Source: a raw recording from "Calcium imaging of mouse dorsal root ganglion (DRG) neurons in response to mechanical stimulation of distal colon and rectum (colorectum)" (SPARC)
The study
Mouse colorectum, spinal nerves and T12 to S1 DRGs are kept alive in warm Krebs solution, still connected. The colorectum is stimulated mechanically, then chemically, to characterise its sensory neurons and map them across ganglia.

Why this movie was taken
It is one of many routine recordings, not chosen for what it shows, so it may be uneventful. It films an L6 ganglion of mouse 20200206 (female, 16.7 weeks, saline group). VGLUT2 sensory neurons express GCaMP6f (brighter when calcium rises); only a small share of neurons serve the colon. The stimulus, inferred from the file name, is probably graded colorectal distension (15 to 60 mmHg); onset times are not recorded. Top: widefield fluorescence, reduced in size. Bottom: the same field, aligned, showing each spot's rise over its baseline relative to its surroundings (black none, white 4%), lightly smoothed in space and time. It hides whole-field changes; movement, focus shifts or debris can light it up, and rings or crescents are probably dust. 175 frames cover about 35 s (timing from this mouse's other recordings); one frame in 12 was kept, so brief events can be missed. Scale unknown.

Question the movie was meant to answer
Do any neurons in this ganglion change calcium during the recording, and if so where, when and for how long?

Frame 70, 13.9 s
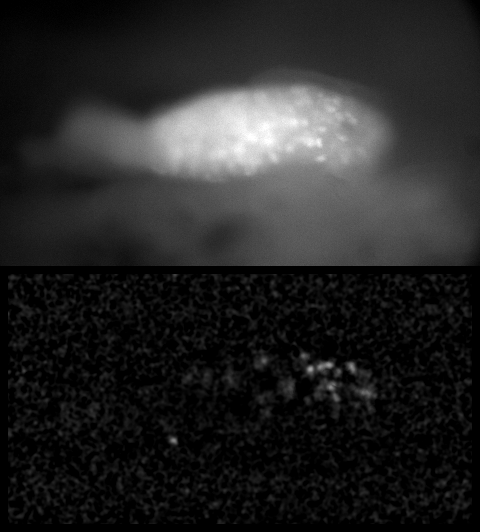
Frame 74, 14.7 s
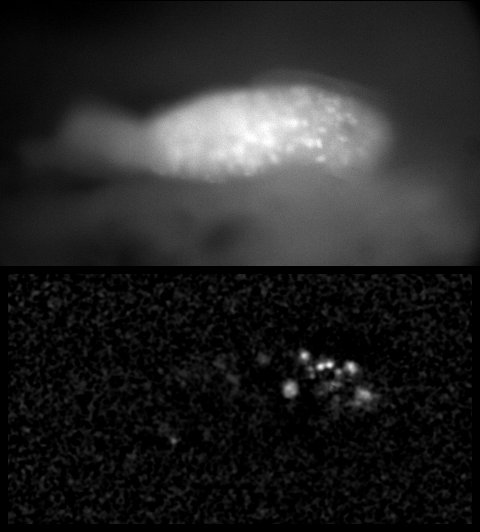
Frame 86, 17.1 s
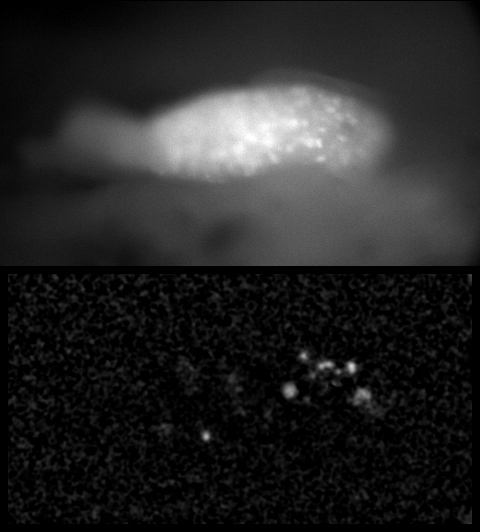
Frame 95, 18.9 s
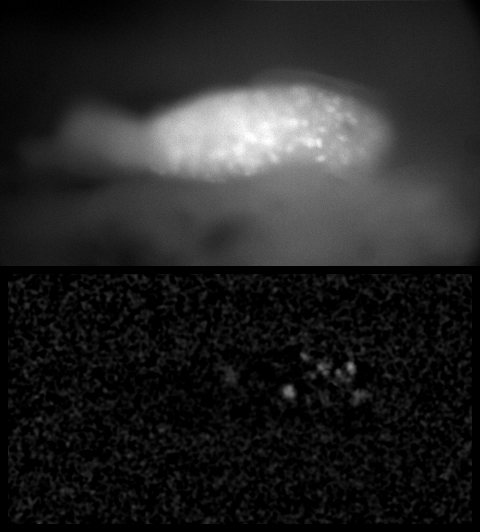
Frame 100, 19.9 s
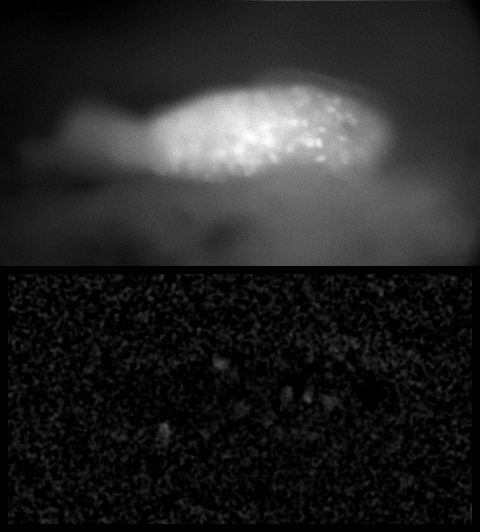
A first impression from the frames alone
A neuron that fires only at the onset of the last three steps. Frames: the same place lights up at 13.9, 20.3 and 27.0 s and is gone within about a second each time, while the tissue stays shifted and the far-end cells stay bright. It is not seen at the first onset near 7.2 s. Inference: a rapidly adapting afferent that signals the dynamic phase of stretch, with a threshold above the first step. It lies far from the sustained group, so phasic and tonic units may sit in different parts of the ganglion, although one cell cannot show that. A transient movement peak at the ganglion edge is the main alternative.

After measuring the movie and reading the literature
Gut neuron blips as pressure steps begin
One small spot in a mouse spinal ganglion, probably a single nerve cell, flashes for about a second as each of the last three of four gut pressure steps begins, but a spot at nearly the same place stays bright for about six seconds when fluid flows through the gut, so why the flashes are brief is not known.

The cause of the brevity could not be tested: no recording varies ramp speed, and pressure and flow are not recorded. What can be judged is whether the blips are real and whether the cell, if one cell, is always brief.

Distending the colon excites sensory neurons in the L6 ganglion, and several bright cells here stay active through each step. One small spot on the lower margin behaves differently. It rises 4.4-5.5% at 3 of 4 step onsets and fades in 1.2-1.6 s; the first step gives nothing. Picked without knowledge of the onsets, its only events above 1.5% are these three.

Movement is the obvious worry at an edge. The spot stays silent at 4 of 4 step ends, though the image changes more at two of them than at any onset. A static image moved by the measured displacement predicts at most 0.56%, and none of 28 margin sites copies it. It appears in unaligned raw pixels. I accept a neuronal calcium signal.

The first reader called it rapidly adapting. Several measurements count against a simple version. A small residual persists on plateaus. In distension at the neighbouring focus it answers 2 of 3 identifiable onsets, with mid-step activity and a longer last burst; at a third focus, 0 of 4. In one of two shear movies a spot at nearly the same place holds 11% for 6.4 s; the other shear movie is uninformative. Yet spot positions differ by 0.8-1.6 px between movies, more than bootstrap error though no larger than about the spot's own width. Two stacked cells therefore remain possible, and the shear argument weakens accordingly.

Three causes stay open: adaptation to stretch, sensitivity to PBS rushing in from the hydrostatic columns, and sparse firing near threshold. Each blip matches the size and duration the source laboratory reports for a single spike, so there may be little firing to adapt. Silence at emptying counts against a pure flow sensor.

The source paper classes neurons by effective stimulus, not time course, and its figures were unavailable. The nearest study, PMC6513768, maps 791 such neurons without an adaptation analysis in the passages read. Rapid adaptation to colon distension is known in splanchnic mesenteric afferents. What remains is one spot in one mouse, a new case of a known kind, with no support for separate phasic and tonic territories. Slowing inflow at constant final pressure would decide.

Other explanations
Shares of the whole, summing to 1.
Movement or defocus at an edge, 0.04: coincides with shifts, but 0 of 4 step ends, 0 of 28 margin sites, and predicted signal at most 0.56%. Focus change was not modelled separately.
Sparse-firing higher-threshold unit that spikes early in each step, 0.36: single-spike-sized transients, late residual, mid-step activity in lyr1. Against: onset timing repeated 3 times and no later event above 1.5% in the main movie.
Intrinsically rapidly adapting stretch afferent (first reader), 0.30: fits 3 onsets of the main movie. Against: 6.4 s shear response if the same cell; mid-step activity and longer burst in lyr1.
Flow or shear sensor caught by PBS rushing in as the valve opens, 0.25: strong shear response, filling from hydrostatic columns. Against: nothing at 4 of 4 step ends, when fluid presumably leaves; nothing at the first inflow; shear may itself distend the gut, as other distension cells also respond; inflow not measured.
Other, 0.05.
Overlapping question: two cells stacked in depth, one brief and one shear-responsive, about 0.3 given the centroid offsets.

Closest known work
Nearest: PMC6513768 (opened). Same lab, L6, same stimuli, 791 neurons; four classes (L6: 29% mucosal, 18.4% muscular-mucosal, 34% LT, 18.2% HT muscular); few spikes at threshold, transients lasting 1-2 s; mucosal, LT-muscular and muscular-mucosal somata widespread, HT-muscular caudal. Left as new: only that one L6 spot responds at step onsets and not on plateaus; no adaptation analysis in the passages read.
PMC7991386 (opened): single-spike GCaMP6f size and duration; no onset-only class in the text read.
PMC6288476 (opened, review): mesenteric afferents often adapt rapidly to distension, but are splanchnic only; muscular-mucosal are pelvic only in mouse. So rapid adaptation to colon distension is known.
PMC4220011 (opened at keywords): splanchnic whole-nerve discharge peaks then adapts to a plateau; multiunit.
PMC3791392 (opened at keywords): rectal endings imaged under maintained stretch; no onset-only unit in passages read. PMC10501318 (opened at keywords): Piezo2 and gut; cites Wolfson et al., which I could not find openly and which may bear on this.

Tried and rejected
Could the processing have made it? Not the bottom-panel filter: it is present in unaligned raw pixels. Not time averaging in my traces: single kept frames were used. Keeping one frame in 12 can hide brief events and makes onset latency good only to about 0.2 s; reduced-size widefield can merge cells at different depths, so the one-cell claim remains open.
Rejected: motion, margin-wide blips, choice of disc and ring, chance timing. Dropped: spatial separation of phasic and tonic units (one cell; PMC6513768 maps show most classes widespread).
Not usable as negatives: lyr0 distension (focus), lyr1 shear (weak stimulus response), S1 movie (common-mode steps). No shear response to the later movement events at frames 48 and 136.
Searches found no imaged onset-only L6 colorectal cell; they cover open titles and abstracts only.

